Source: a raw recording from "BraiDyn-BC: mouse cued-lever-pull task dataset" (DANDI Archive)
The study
25 water-restricted, head-fixed mice were trained over 15 sessions to pull a lever with the right forelimb within 1 s of a tone and hold it for water, during wide-field cortical imaging. The collection links cortex-wide activity to movement and learning.

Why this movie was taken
It is one unselected excerpt of a training session (day 6 of 15; 0 of 359 trials rewarded), awake male VGluT1-Cre::Ai162 mouse VG1-GC#63, 183 days old. GCaMP6s in excitatory neurons reports population calcium through the intact skull, not single cells. Olfactory bulbs top, visual cortex bottom, left hemisphere left. Left panel: blue-excited fluorescence, fixed contrast. Right panel: blue minus violet dF/F (reduces blood-flow signals; some remain on vessels), against each pixel's 25th percentile in this clip, -5.3% (black) to +40.2% (white). 199 frames, 0-59.4 s, about 0.3 s each (9 raw frames averaged), so faster events are blurred. No spatial scale. Tones (0.2 s) with too short a pull: 8.3, 16.1 s; missed: 3.8, 25.3, 29.8, 34.7, 39.0, 43.9, 48.1, 52.3, 57.1 s. Lever pulled: 8.5, 8.9, 9.6, 11.0-12.2, 16.4, 17.4, 20.4, 20.9, 21.8 s. A water drop is logged at 0.0 s, though no trial was rewarded; no licks detected. Load-sensor movement (2 s means) is highest at 8-10 s (3.5), 0-2 s (2.8), 6-8 s (2.7) and 46-48 s (2.5).

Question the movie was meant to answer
Does cortical activity change over the minute, where and when, and does any change relate to tones, lever pulls or body movement?

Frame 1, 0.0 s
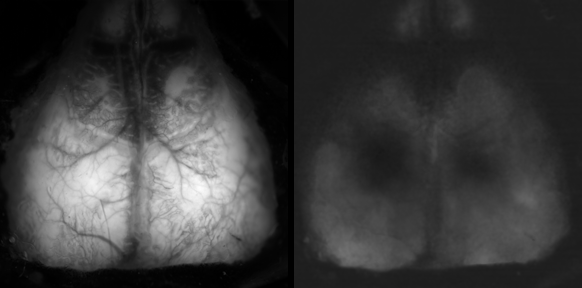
The dorsal cortex of an awake mouse is being read out through its skull: frontal and motor areas lie behind the olfactory bulbs, somatosensory areas at mid-length and to the sides, and visual and retrosplenial areas at the back. Excitatory neurons carry GCaMP6s. Spiking lets calcium in through voltage-gated channels, the indicator brightens within a fraction of a second and fades more slowly, so each spot reports summed activity of many cell bodies and processes, mostly in upper layers. Long-range and callosal connections normally link areas and hemispheres, while arousal and movement can shift the whole sheet. The recording asks whether tones, right-forelimb pulls (driven mainly by left motor cortex) or body movement alter this pattern in a mouse not yet earning reward.

At the start, activity is modest and uneven. Posterior, probably visual, cortex, the lateral margins and a right frontal patch sit several percent above their low reference, whereas a roughly mirrored pair of central territories, probably limb and trunk somatosensory cortex, is near or below it, the left one larger. Load-sensor movement is fairly high in these first two seconds, so this may be a movement-related state, but one frame cannot show that. The streak on the midline follows the sinus and is probably residual blood signal.

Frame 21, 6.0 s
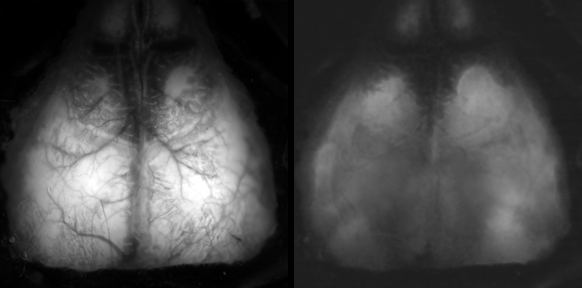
The cortex cycles through distinct bilateral patterns within seconds instead of holding one level. By 0.9 s frontal and lateral areas have fallen, while parts of the central territories and posterior cortex stay higher, so the central trough in the first note was transient. Nearly the whole sheet is low at 2.1 s, yet the olfactory bulbs are bright; mitral and tufted cells may be following sniffing, independently of cortex.

From 3.0 s an anterolateral strip, probably motor and orofacial sensory cortex, lights up on both sides. It peaks at 3.3 s, about 33% above reference in right frontal cortex and half that on the left, and is nearly gone by 3.9 s. It therefore peaks about half a second before the missed tone. The same network rises again at 4.5-4.8 s, falls by 5.4 s and returns at 5.7 s, when a right posterolateral focus joins; by 6.0 s most cortex is raised. The 4.5 s rise comes some 0.7 s after the tone, but three pulses in under three seconds, the first before the tone, look like a repeating internal or facial-movement rhythm more than one auditory response. All precede any pull. Early movement with falling frontal activity also argues against a simple movement link.

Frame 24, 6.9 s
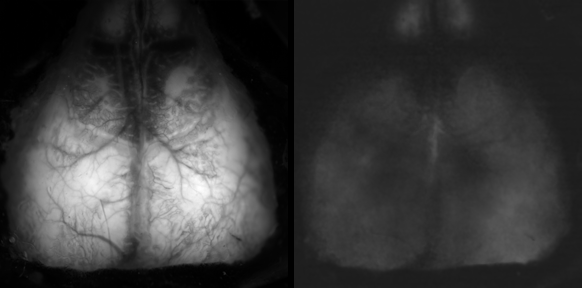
Excitatory neurons across both hemispheres discharge in one brief, near-synchronous burst, then fall quiet. By 6.3 s nearly the whole sheet has jumped, most strongly at the right posterolateral focus (probably visual or posterior parietal cortex), which passes the +40% ceiling. The paired central territories, probably limb and trunk somatosensory cortex, join least. Activity roughly halves by 6.6 s and is low by 6.9 s, with a faint right posterior remnant. The olfactory bulbs barely change, so an illumination flash is unlikely.

The focus was already active at 6.0 s and may have recruited other cortex through long-range and callosal connections, but frontal cortex was also raised and 0.3 s frames cannot resolve the order. This weakens the earlier idea of preparation: no tone or pull occurs here, and the 2 s movement average cannot place the burst relative to movement. An arousal or movement burst remains possible. Its size and brevity also recall the interictal-like events reported in some GCaMP6 lines, though those were usually largest in anterolateral cortex and weak or absent in visual cortex (PMC5604087), so a posterior peak fits them poorly. Electrical recording would be needed to tell.

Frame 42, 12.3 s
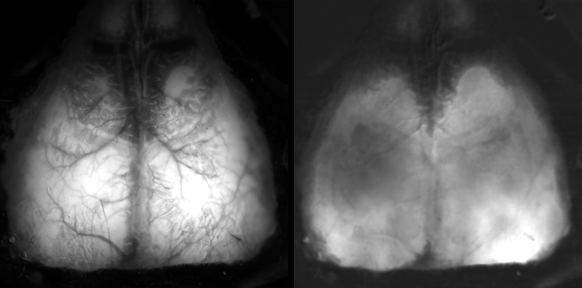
Cortical excitatory neurons pass from a broad activation around the tone and pulls, through a central movement-like pattern, into two more sheet-wide bursts. From 7.2-7.5 s frontal, probably motor, cortex rises, and by 7.8-8.1 s, before the tone, both hemispheres are active. At 8.4-8.7 s frontal cortex drops while the paired central territories hold near 20%. This fits their proposed limb and trunk somatosensory identity and the period of strongest body movement; their bilateral activity suggests whole-body movement more than right-forelimb feedback alone.

The central signal is fading and frontal cortex is below reference at 9.6 s, when the lever is pulled again. By 9.9 s the whole sheet has jumped from under 1% to about 20%, strongest in both visual areas, and by 10.5 s it is nearly gone. The 9.6 s pull could have triggered this burst, although earlier pulls did not start one.

During the long pull only a weak central signal appears at 11.4 s, so holding the lever does not demand large-scale activation. Right posterior cortex starts to brighten by 12.0 s, and at 12.3 s, just after release, nearly the whole cortex jumps again, with that focus at the ceiling and the left central and lateral territory least involved. Three such bursts, at 6.3, 9.9 and 12.3 s, make a recurring network event; arousal responses to pulling and releasing remain possible.

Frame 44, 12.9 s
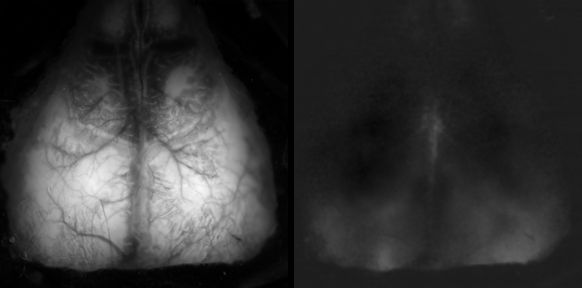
Excitatory neurons end this third sheet-wide discharge as abruptly as the first two. The calcium signal falls by more than half by 12.6 s, and by 12.9 s most cortex is near its reference. Such a fast, parallel drop across both hemispheres suggests that firing stopped almost together and that calcium was then pumped out and buffered, with GCaMP6s unbinding setting much of the visible decay. The central territories, probably limb and trunk somatosensory cortex, dip slightly below reference, more clearly on the left. This could be post-burst suppression or incomplete blood correction. Posterior cortex keeps a weak bilateral remnant, including the right focus and a small left posteromedial spot.

The bursts have followed each other after about 3.6 and 2.4 s, with the same rapid collapse and a posterior peak each time, on both sides at 9.9 s and mainly the right at 6.3 and 12.3 s. This strengthens the recurring-event reading. The latest came with no tone and in a window not among the highest for movement, although a brief response to lever release is still possible.

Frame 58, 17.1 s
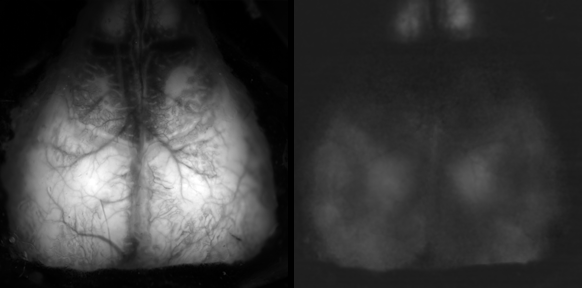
Excitatory cortex passes through a quiet trough, then a left-weighted sensory pattern, then broad activation around the tone and pull. By 13.5 s lateral and posterior areas are below reference, and at 14.4 s posterior cortex is lowest, more on the left, sparing a small right posterior spot. Post-burst suppression is plausible, though vascular correction error could contribute. At 15.0-15.6 s an anterolateral strip, probably whisker or orofacial sensory cortex, activates mostly on the left, before the tone. Spontaneous whisking or facial movement could drive it.

By 16.5 s, just after the tone and first pull, both hemispheres have risen modestly, including posterior cortex. At 17.1 s the paired central territories stand out as posterior activity fades, echoing 8.7 s and supporting a link to pulling. The right one is at least as strong as the left, so posture or whole-body feedback fits better than right-forelimb feedback alone. The olfactory bulbs swing from below reference to bright, perhaps through sniffing. No sheet-wide burst appears in the sampled frames.

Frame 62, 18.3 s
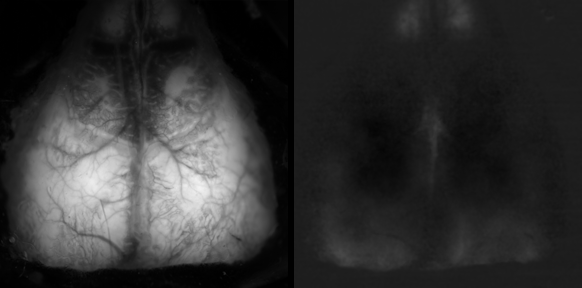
Cortical excitatory neurons fire a fourth sheet-wide burst, then fall silent. Between 17.1 and 17.4 s both hemispheres jump together, the level holds through 17.7 s, and by 18.0 s most of the signal is gone. Posterior, probably visual, cortex is strongest, now on both sides, much as at 9.9 s. The central somatosensory territories, most active just beforehand, gain least, so the burst does not simply amplify the movement pattern. The olfactory bulbs stay steady through the peak and dim later, consistent with an event largely confined to cortex.

The interval of about 5 s since the last burst is longer than the earlier 2.4-3.6 s gaps, so the events recur without a strict rhythm. This one coincides with the 17.4 s pull. The 9.9 s burst also closely followed a pull and the 12.3 s burst a lever release, while the first had neither and several pulls lacked bursts. Body movement is also raised in this window. Pulling could therefore trigger some bursts, result from the same arousal, or coincide by chance.

By 18.3 s the central territories are below reference, lower on the left, with weak posterior activity remaining. This repeats the earlier aftermath and fits post-burst suppression, although blood-correction error could contribute.

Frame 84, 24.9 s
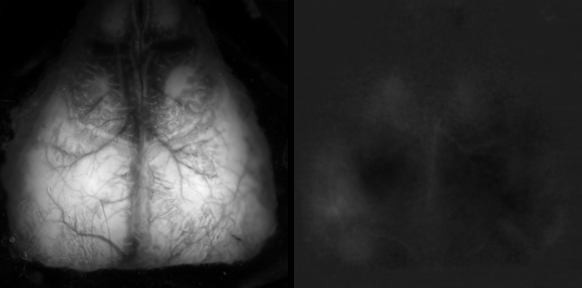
Excitatory activity builds in an anterolateral network, erupts into a fifth sheet-wide burst and then passes to visual networks. By 19.5 s an anterolateral strip on both sides, probably motor and orofacial sensory cortex, is active while most posterior cortex lies below reference, lowest on the right. It surges at 20.4 s, to about 21% on the right and half that on the left, as the lever is pulled, and persists at 20.7 s. At 21.0 s, with the next pull, nearly the whole sheet jumps to about 14%. Right frontal cortex leads at about 33%, while left visual cortex is among the weakest. This burst thus peaks where activity already was, unlike the posterior-weighted earlier ones. Pulling may have helped to trigger it, but right dominance does not fit a right-forelimb command alone.

By 21.6 s frontal cortex has nearly emptied and activity has moved to posterior, probably visual, cortex, with paired foci flaring again at 22.5-22.8 s. The strip returns at 23.1-23.4 s, as strongly as at 20.4 s, with no pull and no burst. Whisking or facial movement could drive both. The central territories rise only with the 21.0 s burst, not with the 20.4 or 21.8 s pulls, which weakens the earlier link to pulling. By 24.9 s most cortex is near reference, with a left central dip.

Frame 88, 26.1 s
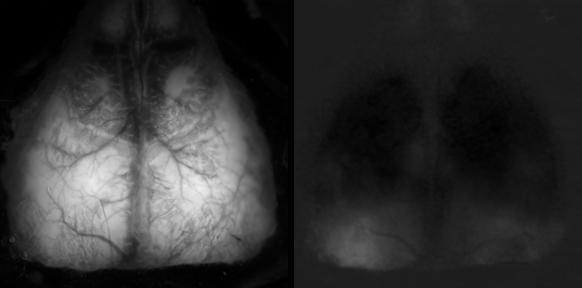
Excitatory neurons fire a sixth sheet-wide burst, then frontal and central cortex fall unusually silent. Both hemispheres jump from near reference at 24.9 s to about 19% at 25.2 s. The right posterior cortex is strongest, as at 6.3 and 12.3 s, and frontal cortex is also high. The paired central territories reach only a low peak, but they climb about as far as frontal cortex, so they are not spared here. The signal weakens at 25.5 s and is mostly gone by 25.8 s. The right posterior focus was not raised beforehand, so build-up there is not required, although a lead shorter than 0.3 s would be missed.

The missed tone at 25.3 s falls too close to separate from onset. A startle-like or arousal response is possible, but similar bursts without tones still favour a recurring internal event. No pull accompanies it, and it comes about 4 s after the 21.0 s burst, within the earlier range of 2.4-5.1 s.

By 26.1 s frontal and central cortex lie below reference on both sides, probably through post-burst suppression, while left posterior, probably visual, cortex outlasts the right.

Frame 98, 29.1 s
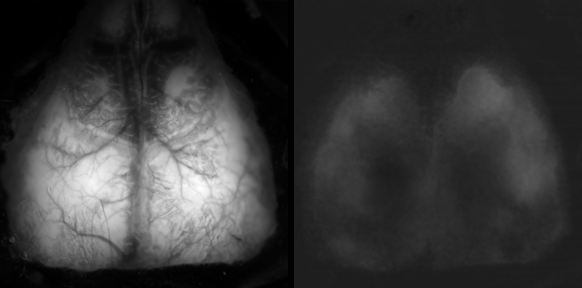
Frontal and central cortex stay quiet for over a second after the burst, then excitatory activity moves from visual to anterolateral networks. Through 27.0 s both frontal and central areas remain below reference, which fits lasting post-burst suppression, perhaps with some vascular error. Paired posterolateral foci, probably visual cortex, fade at 26.7 s and brighten again at 27.0 s, so at least this second signal is renewed firing and not slow GCaMP6s decay. By 27.6 s frontal cortex has recovered to about reference as the right posterior focus drops out.

From 28.2 s a frontal and lateral band, probably motor and whisker or orofacial sensory cortex, rises on both sides, while the central territories stay low. It persists at 29.1 s, stronger on the right, before the 29.8 s tone and without a pull; spontaneous whisking or facial movement is plausible. At 28.5 s the right posterior focus flares briefly without reaching the ceiling or being followed by a sheet-wide burst in the sampled frames, so its activity alone probably does not suffice to trigger one.

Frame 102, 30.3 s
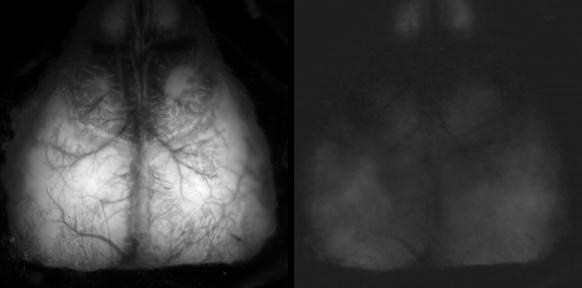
Excitatory neurons fire a seventh sheet-wide burst, strongest at the front. Both hemispheres jump between 29.1 and 29.4 s, and frontal, probably motor, cortex peaks first, higher on the right, where the preceding anterolateral activity was strongest. By 29.7 s frontal cortex is falling while left posterior, probably visual, cortex has brightened further, so the burst's weight shifts backward. Travelling recruitment or longer posterior firing could explain this. Like the 21.0 s burst, it is led by the network already active, and the right posterior cortex is not a fixed source. The paired central territories gain least.

The burst precedes the 29.8 s tone and has no pull, which argues against either as its trigger. The cortical signal keeps collapsing after the tone, so no separate tone response is seen. Gaps of about 2-5 s fit irregular, possibly interictal-like events, and bursts continue after pulling has stopped. By 30.3 s only weak posterior activity remains, while the olfactory bulbs brighten, probably with sniffing.

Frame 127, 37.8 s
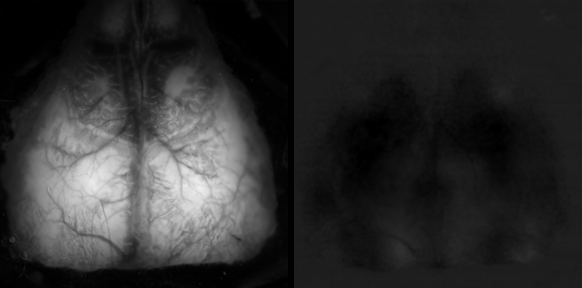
Excitatory activity alternates between anterolateral and visual networks and is twice overrun by sheet-wide bursts, the eighth and ninth. After a trough, frontal and lateral cortex, probably motor and orofacial sensory, is active on both sides at 31.5 s, while lateral posterior, probably visual, cortex falls below reference, lowest on the right. No pull occurs, which again favours facial movement or an internal network switch over a lever command. By 32.1-32.7 s weak posterior activity has joined.

The strip brightens again at 33.3 s, and at 33.6 s nearly the whole sheet jumps. The burst still grows at 33.9 s, to about 18%, as its peak moves to right posterior cortex. It is gone by 34.5 s, before the 34.7 s tone, so the tone did not cause it. Visual foci outlast it to about 35 s without a clear tone-locked step.

Posterolateral foci return at 36.6 s, stronger on the right, and at 36.9 s another burst follows, weaker at about 14% and again strongest in right posterior cortex. It comes some 2 s after the tone and without a pull, so both bursts look internally driven. By 37.8 s frontal and central cortex are below reference, the usual aftermath.

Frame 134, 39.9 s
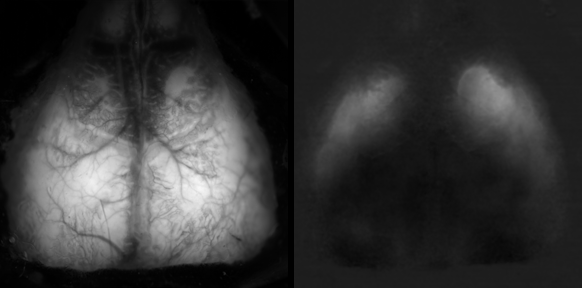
Excitatory neurons climb out of the bilateral trough in stages, ending with an abrupt anterolateral activation and no sheet-wide burst in the sampled frames. At 38.1 s the silence deepens in frontal, lateral and posterior cortex, but paired patches beside the midline, probably trunk somatosensory or adjoining parietal cortex, stay higher. By 38.4 s their activity reaches back and outward toward visual cortex, so the quiet is regionally selective.

At 39.0 s the anterolateral strip and olfactory bulbs are brighter, too close to the tone to separate response from ongoing activity. Posterolateral foci, probably visual cortex, join at 39.3 s and outlast the strip at 39.6 s.

By 39.9 s the strip surges on both sides, stronger on the right, while posterior cortex falls. About 0.9 s after the tone is late for direct auditory drive, and no pull follows. Tone-triggered whisking or facial movement is possible, but similar tone-free episodes and the low frontal signal after earlier tones favour spontaneous switching.

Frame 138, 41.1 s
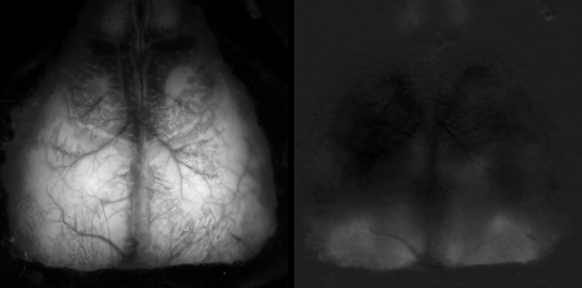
Excitatory neurons fire a tenth sheet-wide burst, and it follows directly on the anterolateral activation. By 40.2 s both hemispheres have jumped, including posterior cortex that was below reference 0.3 s earlier. Frontal, probably motor, cortex is strongest, higher on the right, and the left central territory stays among the dimmest. As at 21.0 and 29.4 s, the burst is weighted toward the network already active, so the 39.9 s surge may have been its leading edge and not a separate network switch. Similar strips at 23.4 and 31.5 s were not followed within a second by a burst, so this state may favour a burst without ensuring one.

The tone came over a second earlier and no pull occurs, which again favours an internal, possibly interictal-like event. The signal collapses by 40.8 s. By 41.1 s frontal and central cortex are below reference, lower on the left, probably suppressed. Both visual areas stay raised; the right is still falling, but the left holds level from 40.8 s, which suggests some continued firing there as well as slow indicator decay.

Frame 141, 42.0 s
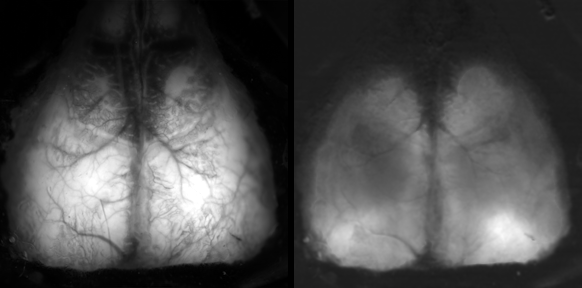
Excitatory neurons sink into deeper silence and then fire an eleventh sheet-wide burst, only about 1.8 s after the tenth peaked. At 41.4 s frontal, central and lateral cortex reach their lowest level, deeper on the left, while visual activity fades. By 41.7 s these areas have partly recovered, probably as post-burst suppression lifts, and almost the whole sheet is quiet. Both hemispheres then jump within one frame at 42.0 s. The raw fluorescence brightens too, so this is not just a product of blood correction.

The right posterior focus is again strongest, the left visual area next, and the left central territory stays among the dimmest. The burst's weight has moved from frontal to posterior cortex within two seconds. Visual cortex was nearly silent just beforehand, which weakens my idea that a burst favours the network already active, though a build-up under 0.3 s would be missed.

With no tone or pull nearby, an internal, possibly interictal-like event still fits best. The short gap widens the earlier 2.4-5.1 s range and rules out an obligatory refractory period of several seconds.

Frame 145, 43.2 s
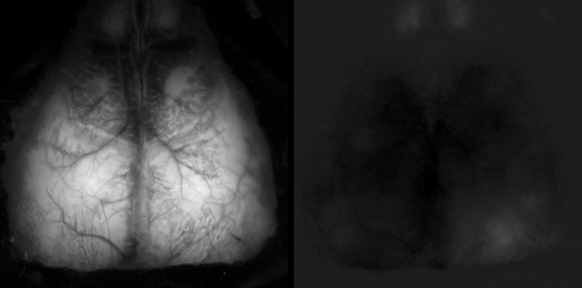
Excitatory neurons across the cortex hold the eleventh burst for two frames, then fall silent almost everywhere except a right posterior patch. The signal is only slightly lower at 42.3 s, drops to about a third by 42.6 s, and by 42.9 s frontal cortex is already below reference. The bursts at 17.4 and 29.4 s had similar two-frame peaks, so this one is not unusually long. Firing may have continued into the second frame, though slow GCaMP6s decay and where onset fell within the 0.3 s averaging could stretch the peak.

By 43.2 s suppression has probably spread through frontal, central and left posterior cortex. The left visual area drops out, unlike after the tenth burst, while right posterior cortex, the burst's strongest region, keeps a weak signal, perhaps from local firing that outlasts the rest. The midline over the sinus is among the darkest places, so delayed blood-volume change probably deepens the trough.

The olfactory bulbs brighten meanwhile, again independently of cortex. The collapse precedes the 43.9 s tone, and no pull accompanies it.

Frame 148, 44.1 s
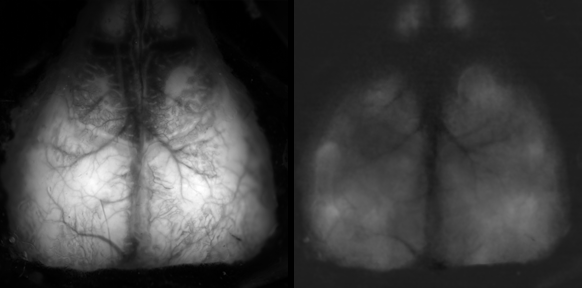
Excitatory neurons fire a twelfth sheet-wide burst straight out of the post-burst trough, about 1.5 s after the eleventh began. Both hemispheres jump within one frame at 43.5 s. Right frontal, probably motor, cortex reaches the ceiling, posterior visual areas are also strong, and the central territories peak lower, about level with lateral cortex. Frontal cortex was below reference 0.3 s earlier, so the trough does not prevent re-ignition. Rebound as suppression lifts is one possible trigger. Silent frontal cortex becoming the strongest site further weakens the idea that prior activity sets a burst's focus.

Three bursts in about 3.3 s form a cluster, suggesting temporarily raised network excitability. The burst precedes the 43.9 s tone and no pull occurs, favouring an internal, possibly interictal-like event. The signal keeps falling through the tone, so no separate auditory response is evident by 44.1 s. Frontal cortex fades faster than posterior cortex, and by 44.1 s a weak, broad signal remains. The olfactory bulbs brighten as cortex declines, again independently.

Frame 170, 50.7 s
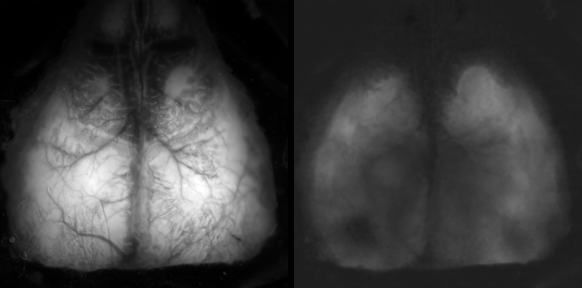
Excitatory neurons leave the burst cluster through a posterior and central rebound and a trough, then switch from a central, movement-related pattern to an anterolateral one. At 44.4 s left visual cortex brightens again to about 20%, and by 44.7 s the central territories stand out on both sides while frontal cortex fades. This begins about half a second after the missed tone, so a tone-evoked movement is possible, but so is continued activity from the cluster. By 45.3 s frontal, medial and posterior cortex lie below reference, probably through post-burst suppression plus some vascular error, while the central territories are the last to fade, by 45.6 s.

They brighten again from 46.2 to 47.4 s, joined by the posterior margin, stronger on the right. The load sensor shows raised movement at 46-48 s and no pull is logged, so limb and trunk feedback from whole-body movement or posture fits better than pulling itself.

By 48.6 s, after the 48.1 s tone, the central signal has faded and an anterolateral strip is faintly active. It is clear at 49.2 s as left visual cortex falls below reference, and builds to 50.7 s, stronger on the right. This slow rise without a pull fits facial movement or a spontaneous network switch better than direct auditory drive. The olfactory bulbs fall from bright to below reference by 49.2 s, perhaps as sniffing changes. No sheet-wide burst occurs in these six seconds.

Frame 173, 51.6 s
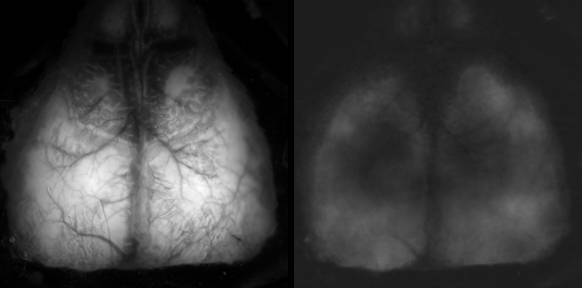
Excitatory neurons fire a thirteenth sheet-wide burst, about 7.5 s after the twelfth began, the longest gap so far. Both hemispheres jump within one frame at 51.0 s, fall to little more than half by 51.3 s and are mostly quiet by 51.6 s. It follows an anterolateral build-up, as at 21.0, 29.4 and 40.2 s, but here the right posterior focus saturates. So that state may favour bursts, but it does not fix where they are strongest.

Within posterior cortex, a left patch that was low at 50.7 s, and a weaker right counterpart, stay dimmer than their surroundings. These may be primary visual cortex, placing the strongest firing in neighbouring higher visual or parietal areas.

The burst precedes the 52.3 s tone and has no pull, again favouring an internal, possibly interictal-like event. By 51.6 s the central territories are the quietest, only 2-4% above reference and lower on the left, while anterolateral and posterior cortex stay weakly raised. The olfactory bulbs brighten only as the cortex quiets, again out of step with it.

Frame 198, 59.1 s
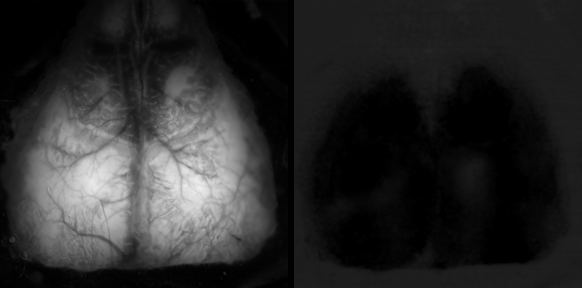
Excitatory neurons send several surges through the anterolateral network, fire a fourteenth sheet-wide burst and sink into one of the deepest silences of the clip. Anterolateral strips and small posterolateral foci, weak at 52.8 s, leap at 53.1 s to nearly 30% in frontal cortex on both sides, about 0.8 s after the tone, and are gone by 54.0 s. The strip surges again at 55.2 and 56.1 s, stronger on the right, with visual cortex below reference at 55.2 s and right lateral, probably whisker, cortex bright at 56.1 s. The later surges have no tone or pull nearby, so facial movement or spontaneous switching remains the better reading, though the first could include a late tone-triggered movement.

By 57.0 s most cortex is quiet again. At 57.3 s, just after the 57.1 s tone, nearly the whole sheet jumps to about 15%, somewhat stronger posteriorly. A startle or arousal response is possible, but most tones, including those at 48.1 and 52.3 s, were followed by no burst at this delay. The burst holds at 57.6 s, falls by 57.9 s and leaves posterior and paramedian remnants at 58.2 s.

By 59.1 s nearly the whole sheet is below reference, except mainly the right paramedian patch, probably trunk somatosensory or parietal cortex. Post-burst suppression now explains this best, with some vascular error possible.

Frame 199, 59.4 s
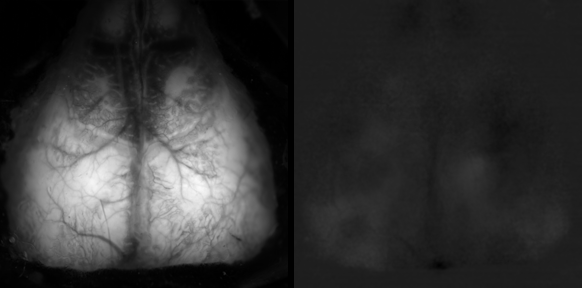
Excitatory neurons across both hemispheres come out of the silence together. Within 0.3 s, nearly the whole sheet climbs from well below reference to about reference or a few percent above, far short of a burst. Such a fast, bilateral return fits the end of a shared quiet state, with firing resuming through common thalamic or arousal drive. It also makes slow blood-volume error an unlikely main cause of the 59.1 s trough.

The right paramedian patch, probably trunk somatosensory or parietal cortex, was the least silenced and is still among the most active. Posterolateral cortex rises on both sides, and on the left it surrounds a dimmer patch. This repeats the 51 s pattern and again suggests higher visual areas outpacing primary visual cortex. A right lateral area lags slightly below reference.

The olfactory bulbs dim as cortex recovers, again out of step. The last tone was over 2 s earlier and no pull occurs, so this transition also looks internally driven. The clip ends before showing whether a burst follows.

